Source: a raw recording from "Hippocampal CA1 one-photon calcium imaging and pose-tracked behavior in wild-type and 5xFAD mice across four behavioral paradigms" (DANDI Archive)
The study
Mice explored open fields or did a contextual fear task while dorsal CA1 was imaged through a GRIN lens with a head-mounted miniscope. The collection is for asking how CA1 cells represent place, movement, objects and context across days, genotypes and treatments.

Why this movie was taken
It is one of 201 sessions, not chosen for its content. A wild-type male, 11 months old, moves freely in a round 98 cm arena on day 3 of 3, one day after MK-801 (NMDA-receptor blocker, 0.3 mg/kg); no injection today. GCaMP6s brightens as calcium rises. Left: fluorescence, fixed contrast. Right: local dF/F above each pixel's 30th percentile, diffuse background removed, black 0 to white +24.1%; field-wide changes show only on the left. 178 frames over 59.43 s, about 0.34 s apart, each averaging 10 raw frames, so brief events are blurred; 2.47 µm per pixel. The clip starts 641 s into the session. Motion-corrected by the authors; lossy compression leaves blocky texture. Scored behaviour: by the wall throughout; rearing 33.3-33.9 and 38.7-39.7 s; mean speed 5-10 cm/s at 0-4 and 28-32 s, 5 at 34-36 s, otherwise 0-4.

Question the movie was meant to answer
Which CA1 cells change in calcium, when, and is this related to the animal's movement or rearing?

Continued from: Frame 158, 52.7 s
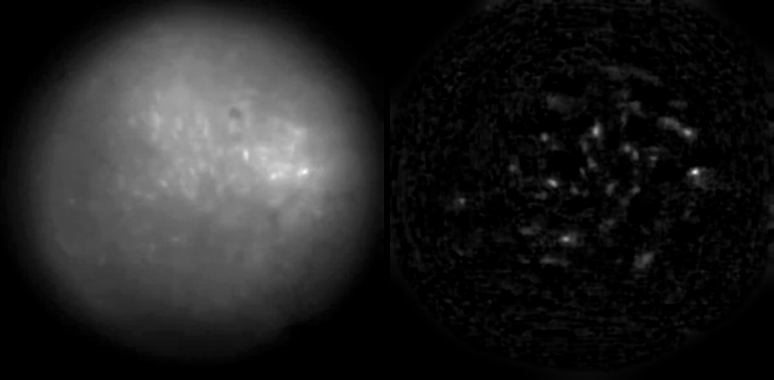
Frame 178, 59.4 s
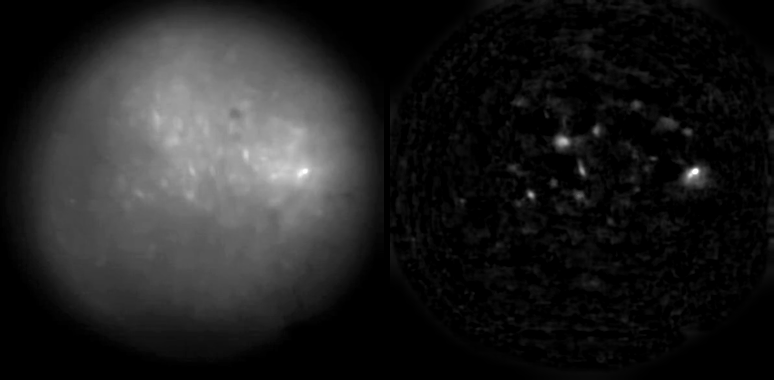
CA1 narrows its activity to fewer cells, one of them strong, while the mouse stays below 5 cm/s without rearing. The cell at the cluster's outer edge stays active for the whole 7 s and steps up further at about 56 s, also in raw fluorescence. GCaMP6s decay from one burst would not do this, so it probably keeps spiking. From about 58.4 s a lobe beside it brightens while the cell itself holds level, so the final broadening probably comes from a co-active neighbour rather than scattered light alone.

The low cells fade by 55.1 s, fitting reduced firing. The upper cell that fired at 43.6 s switches on again by 53.1-53.7 s, holds to 56.1 s and then decays, while the cell above the mid-field group dims and rebrightens by 57.1 s. A slender source appears by 55.7 s, fades and returns at 59.1-59.4 s, as two other cells become strongly active, one of them the cell above the mid-field soma last bright at 20-28 s. Shared input could recruit these together; a small focus shift could add to the slender source, but the fine contrast of the raw image shows no clear change.

Across the minute, cells turn over at every scored speed, many fire more than once, and no cell shows a repeatable response to the two rears. Place coding remains possible but untested without position.

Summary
CA1 pyramidal cells turn excitatory and inhibitory input into sparse spike bursts. Each burst admits calcium, which GCaMP6s reports with a fast rise and a fade lasting a second or more. Throughout this minute a small, changing set of cells was active, and many sites fired more than once. During walking at 0-4 s, activity passed between cells in staggered steps, and several groups switched on almost together at 5.4-5.7 s, after slowing. From 6 to 28 s cells kept handing over at below 5 cm/s, while the mid-field soma stayed active or rebrightened repeatedly and the bright cluster's near edge strengthened by 26.2 s. More cells joined at 29.5-30.2 s as the walk quickened and the whole raw field brightened by about 16%; others joined around the rears. Activity ran down by 47.7 s, rebounded in mid-field by 49-50 s, then narrowed to fewer cells, led by the cluster's outer-edge cell at 59.4 s. Selective onsets and decays at fixed sites, often also in raw fluorescence, make spike-driven calcium the likeliest source.

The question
The movie answers this partly. It shows clearly which sites change and when: compare the different active sets at 0.0, 15.4, 26.2, 40.6 and 59.4 s. For single cells it does not establish a link to movement. Recruitment followed slowing (5.4 s) and faster walking (29.5-30.2 s), but similar turnover occurred at 6-28 s and 40-59 s, below 5 cm/s, and the locally active area did not follow speed convincingly (r = 0.29 over 2 s bins). The diffuse raw brightness did: it rose with mean speed (r = 0.68, matched by none of 29 time-shifted alignments), inside and outside the active cells. Its cause is not settled. For rearing, the row cell bright at 33.6 s was already strong at 32.9 s, before the first rear, and did not rise with the second; the broader group at 38.6-40.3 s outlasted that rear and grew as the whole field brightened. Two rears, coarse speed bins and no position trace cannot exclude weak movement, rearing or place effects, and one clip without a matched control cannot show an MK-801 effect.

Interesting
1. Several sites fire again after silence. The cluster's outer-edge site steps up at 10.4 and 14.1-14.4 s, is weak at 26.2 s, and returns from 52.0 s; the elongated low cell rises at 2.0, 9.1, 12.4 and 17.5 s; one close-pair member fires at 18 and 31.6 s. The same cells probably returned, perhaps because the mouse revisited a place or because an internal sequence recurred. I am fairly sure of the recurrence, not the cause. Align cell-extracted traces with position over many laps, against time-shifted data.

2. Two neighbours about 50 µm apart rose together at 14.8 s and faded together, whereas other adjacent cells alternated. That spacing makes overlap of two in-focus cell bodies unlikely, but scattered light could still mix them, and the pair fired together only once. Shared input is possible; confidence is low. Test whether their correlation recurs after source separation, and use two-photon imaging of similar pairs.

3. The raw field brightens with walking, most abruptly at 29.9-30.2 s and again toward 41 s, and three other sessions of the same collection, from three mice including this one, show the same sign (r = 0.49 to 0.71, part of it slow drift). More active neuropil and out-of-focus cells during locomotion would fit, but blood flow, focus or illumination could do the same; confidence in the association is moderate, in a neural cause low. Add a calcium-insensitive reference channel, finer speed, LFP and pupil size.

